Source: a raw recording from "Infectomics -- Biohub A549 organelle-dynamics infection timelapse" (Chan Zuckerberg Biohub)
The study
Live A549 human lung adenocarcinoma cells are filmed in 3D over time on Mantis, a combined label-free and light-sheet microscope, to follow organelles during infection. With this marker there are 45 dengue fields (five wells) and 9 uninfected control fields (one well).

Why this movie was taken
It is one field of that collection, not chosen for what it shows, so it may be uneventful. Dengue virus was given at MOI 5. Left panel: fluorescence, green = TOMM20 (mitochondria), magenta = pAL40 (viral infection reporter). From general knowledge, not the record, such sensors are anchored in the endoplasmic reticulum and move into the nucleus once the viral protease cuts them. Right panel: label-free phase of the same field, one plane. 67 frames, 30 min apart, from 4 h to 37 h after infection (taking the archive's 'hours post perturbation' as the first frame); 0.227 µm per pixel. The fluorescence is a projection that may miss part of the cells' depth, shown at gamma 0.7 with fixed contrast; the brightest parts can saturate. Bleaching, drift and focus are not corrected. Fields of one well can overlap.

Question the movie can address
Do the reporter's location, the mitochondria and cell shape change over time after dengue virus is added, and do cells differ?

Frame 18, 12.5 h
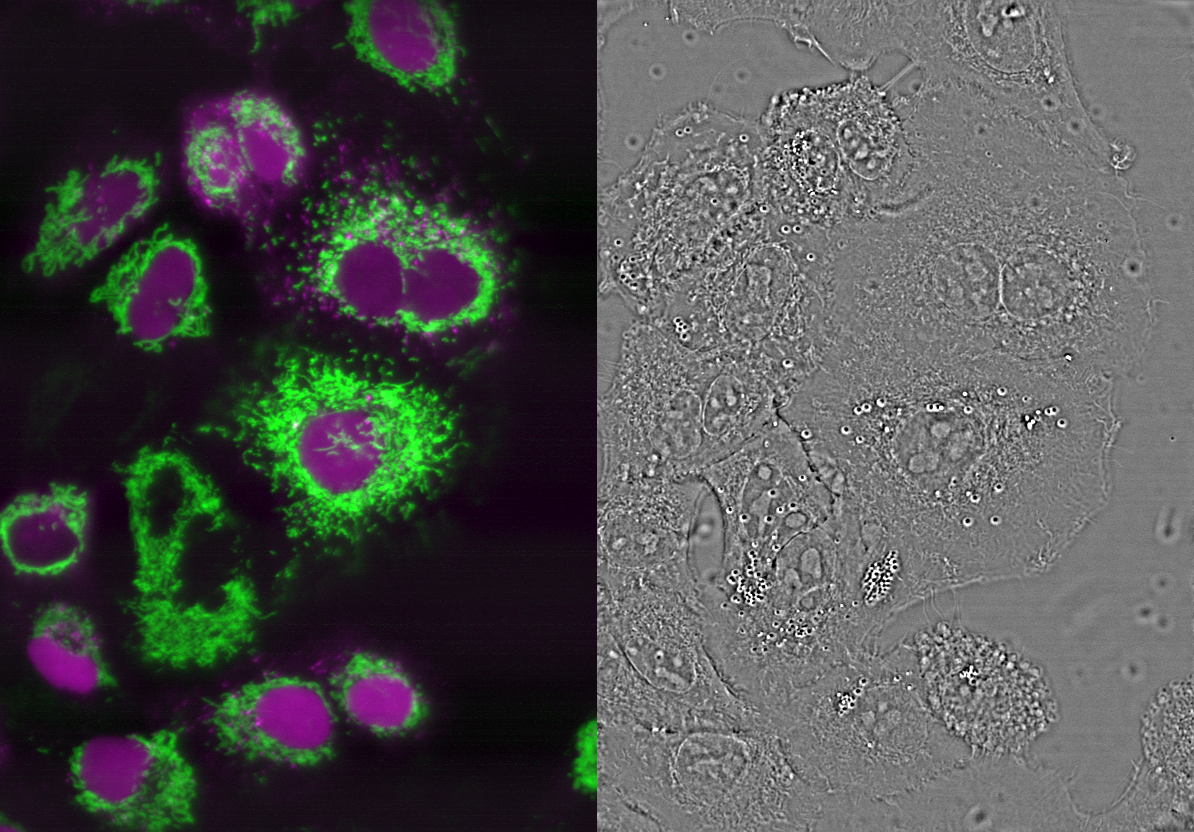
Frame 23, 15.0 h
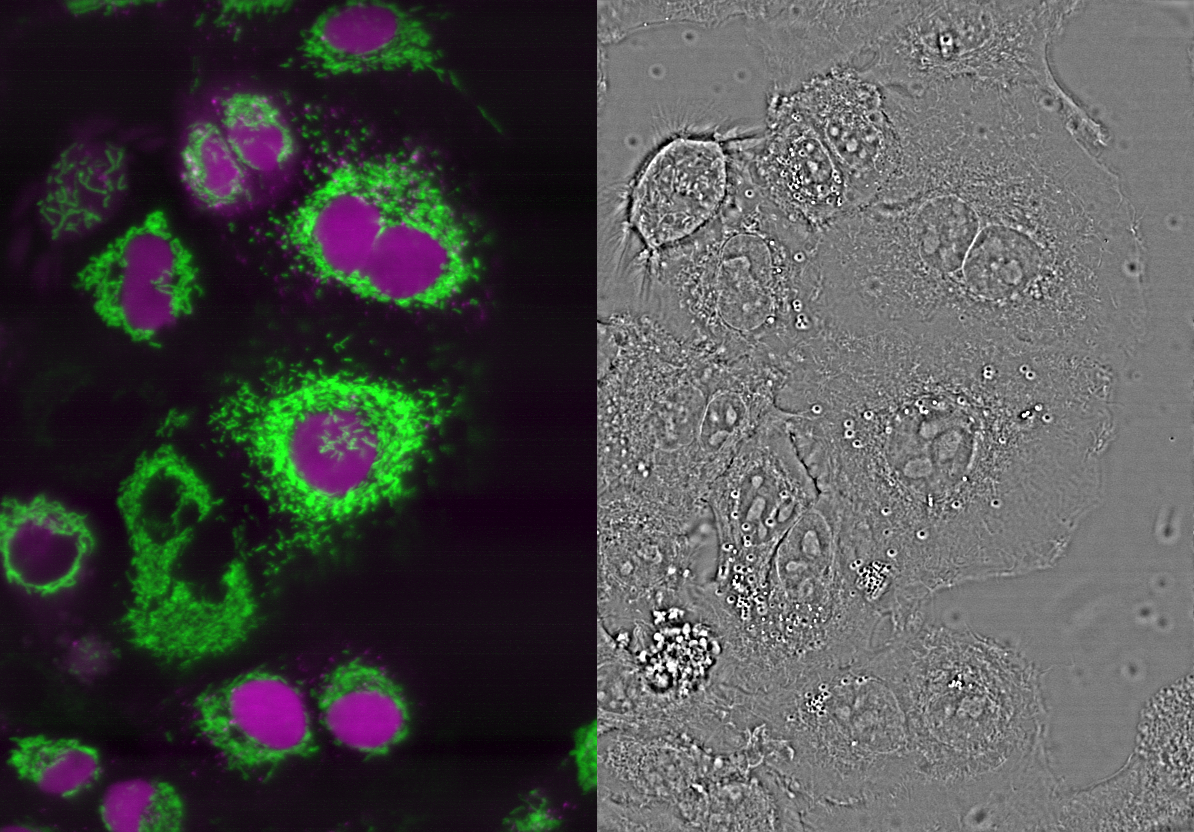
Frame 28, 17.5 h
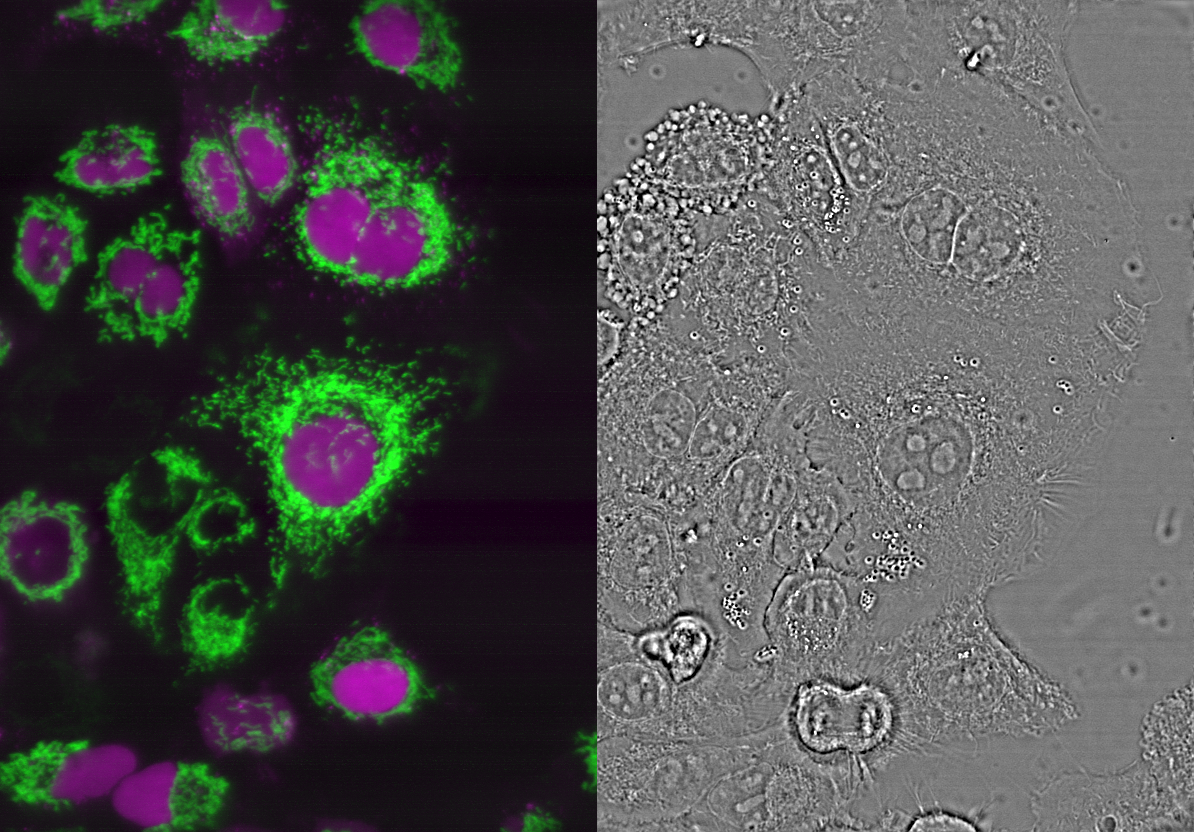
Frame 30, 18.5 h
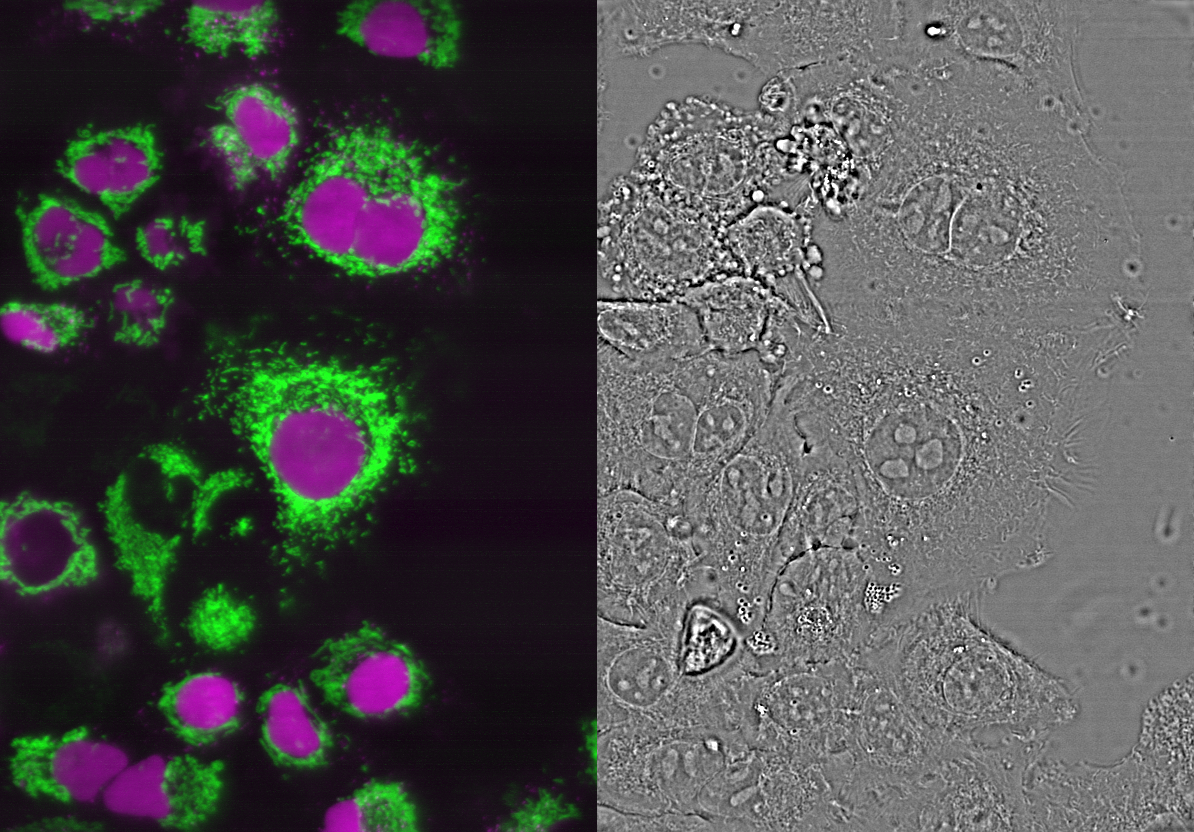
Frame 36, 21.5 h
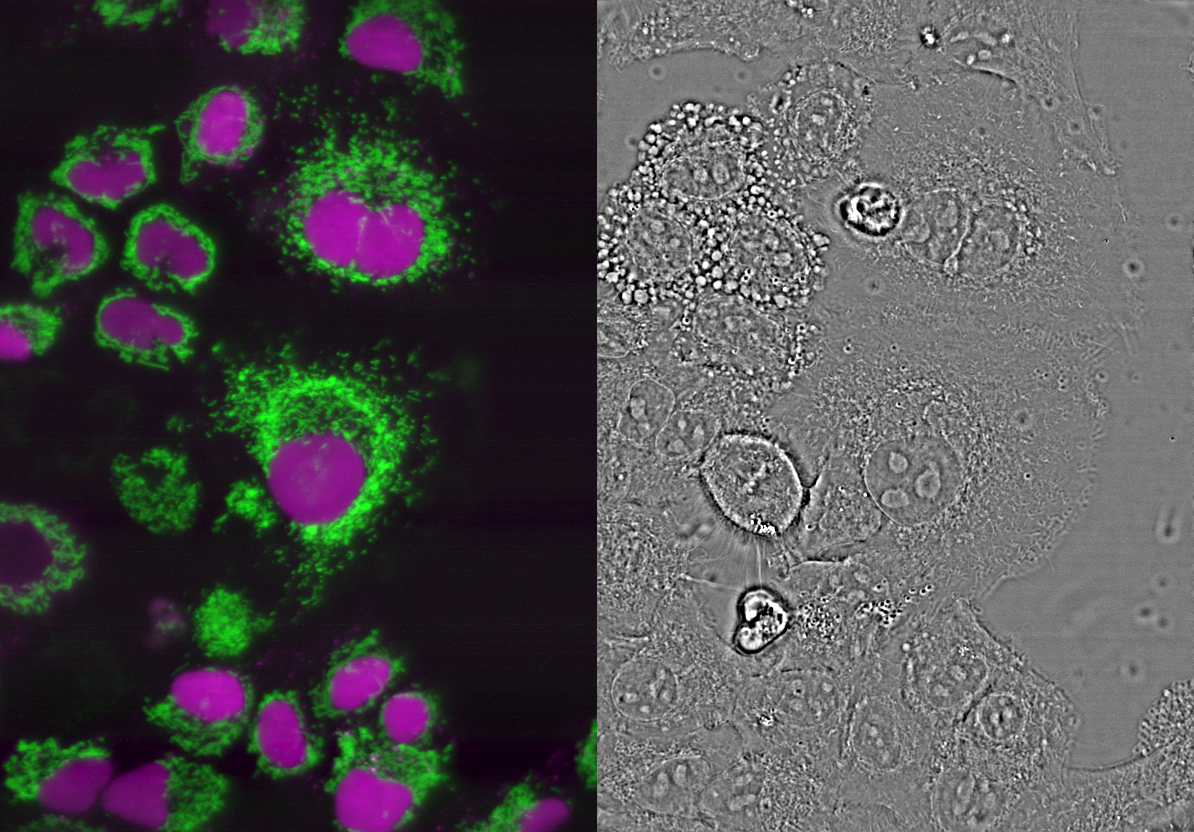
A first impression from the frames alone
Daughter nuclei refill with reporter far faster than the mother's nucleus first filled. In the frames, nuclear pAL40 disperses at rounding and is back in daughter nuclei within about 0.5-1 h (upper-left pair by 16 h, lower pair daughters by 18 h and 20 h), whereas first filling took several hours. Dim daughters of the left-edge cell stay dim. This suggests that already cleaved reporter is inherited, so counts of bright nuclei would overstate new infections. Whether the daughters also inherit active replication is unknown.

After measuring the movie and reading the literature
Dividing infected cells pass their reporter to daughters
When a dengue-infected cell whose nucleus already glows divides, the glow spreads through the rounded cell and is back in both daughter nuclei within about half an hour to an hour, most simply because reporter already cut in the mother is shared and re-imported, although this cause was not tested directly.

What was not tested comes first. No protease block or viral stain exists here, so that daughters inherit cut reporter is inference. The one available check, whether daughters hold only what the mother held, is inconclusive: half an hour after the first measured frame the summed signal exceeds the mother's in 9 of 11 mitoses and exceeds 1.25 times it in 5.

What is seen is clear. The reporter begins around the nucleus and enters it over hours. When a bright-nucleus cell enters mitosis the signal spills out, in one cell while it is still flat (frame 27). The rounded cell is evenly lit at 0.17-0.40 of the mother's nuclear level. In 22 of 22 daughters from 11 of 11 measured mitoses in three wells the level is back to 0.76-1.31 of the mother's; 10 of the 11 mitoses did this by the next frame, the eleventh after about 1 h. Seven of these came from a search that required fairly bright daughters, so they show repetition, not frequency. In the main movie all five followed refilled.

First filling took about 3-4 h in 4 of 4 main lineages and 2-3 h in 4 of 7 elsewhere. One was unresolved and two seemed to jump within 1 h, possibly through tracking errors I did not check. The contrast is therefore firm for this movie and likely, not universal, elsewhere. It compares different processes: first filling follows viral cutting, refilling needs only import.

Cells that divided with an unfilled nucleus did not refill fast: the upper pair filled gradually, and the left-edge cell excluded reporter from its chromosomes and the daughter in view stayed dim. In uninfected cells 2 of 3 closely viewed divisions gave dark daughter nuclei; the third was blurred. These comparisons are by eye. They argue that division alone does not load nuclei and that a cleaved pool must already exist.

Could the projection produce this? Not the redistribution pattern. But it under-reads rounded cells (2069 to 816 in one) and may over-read small thick nuclei, so totals and exact concentrations are unreliable. Frames 30 min apart only bound the speed.

I judge re-import of inherited cut reporter about 85% likely as the main cause, with continued cleavage a live addition. By inference, counts of bright nuclei mix infection with division: five divisions here by 20 h each add one. The daughters may still be truly infected.

The record has no paper. The nearest paper opened, a Zika sensor in A549 and other cells (PMC5850402), shows hours-long first translocation; the passages read show no daughters. The mechanism is ordinary open mitosis; what is left is a documented caution for this kind of reporter.

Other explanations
1) Fresh cleavage by inherited, active protease fills the daughters. Against as main cause: return in one or two frames where build-up took 2-4 h in 8 of 11 lineages. For: sums above 1.25 in 5 of 11 half an hour later and the continued rise in A. About 10% as main cause; about 40-50% as a later contribution.
2) Projection or focus artefact. It distorts totals (C 2069 to 816 and back) and may raise the apparent concentration of small thick nuclei. It does not explain even filling of the cytoplasm, the flat leaking cell C, or the different look of uncleaved and control mitoses. About 3%.
3) Mitosis itself lets uncleaved reporter into nuclei. Against: left-edge cell and 2 of 3 closely viewed control divisions, by eye only. About 2%.

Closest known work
Nearest, opened (passages): PMC5850402, NS4B-NLS-GFP Zika reporter, including A549 lines. Same: protease-dependent move to the nucleus, first seen at about 8-9.5 h and nearly complete at about 10-12.5 h, none in mock; it proposes using the tool to study mitosis. Different: the passages returned show no daughter cells. Left as new: documented diffuse stage and fast refill in daughters of dengue-reporter-positive cells.
PMC9640912, opened (passages): dengue dual ER reporter, linear nuclear rise, none in mock; no daughter result in the passages returned.
PMC12197577, opened (review passages): surveys such sensors; nothing on daughters in the passages returned.
PMC5697845, opened (passages): dengue protease-Cre sensor; nothing on daughters in the passages returned.
Release of nuclear cargo at envelope breakdown and re-import afterwards is established knowledge; two searches listed no paper showing exactly this and I opened none of those listed.

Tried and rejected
Whole-cell mass balance: rejected as proof, since totals drop in all four rounded cells. Automatic finder: many false hits among early ER puncta and biased to refilling daughters, so events were kept only after viewing montages and no rate is claimed. One gallery row (other3 from frame 13) was dropped because it runs into the neighbouring division. One daughter of the other3 frame-17 division was lost after the second frame; its later values are ignored. Backtracks of first filling in other movies were not checked by eye. Control nuclei were not measured numerically. Two other4 divisions were seen, not measured.

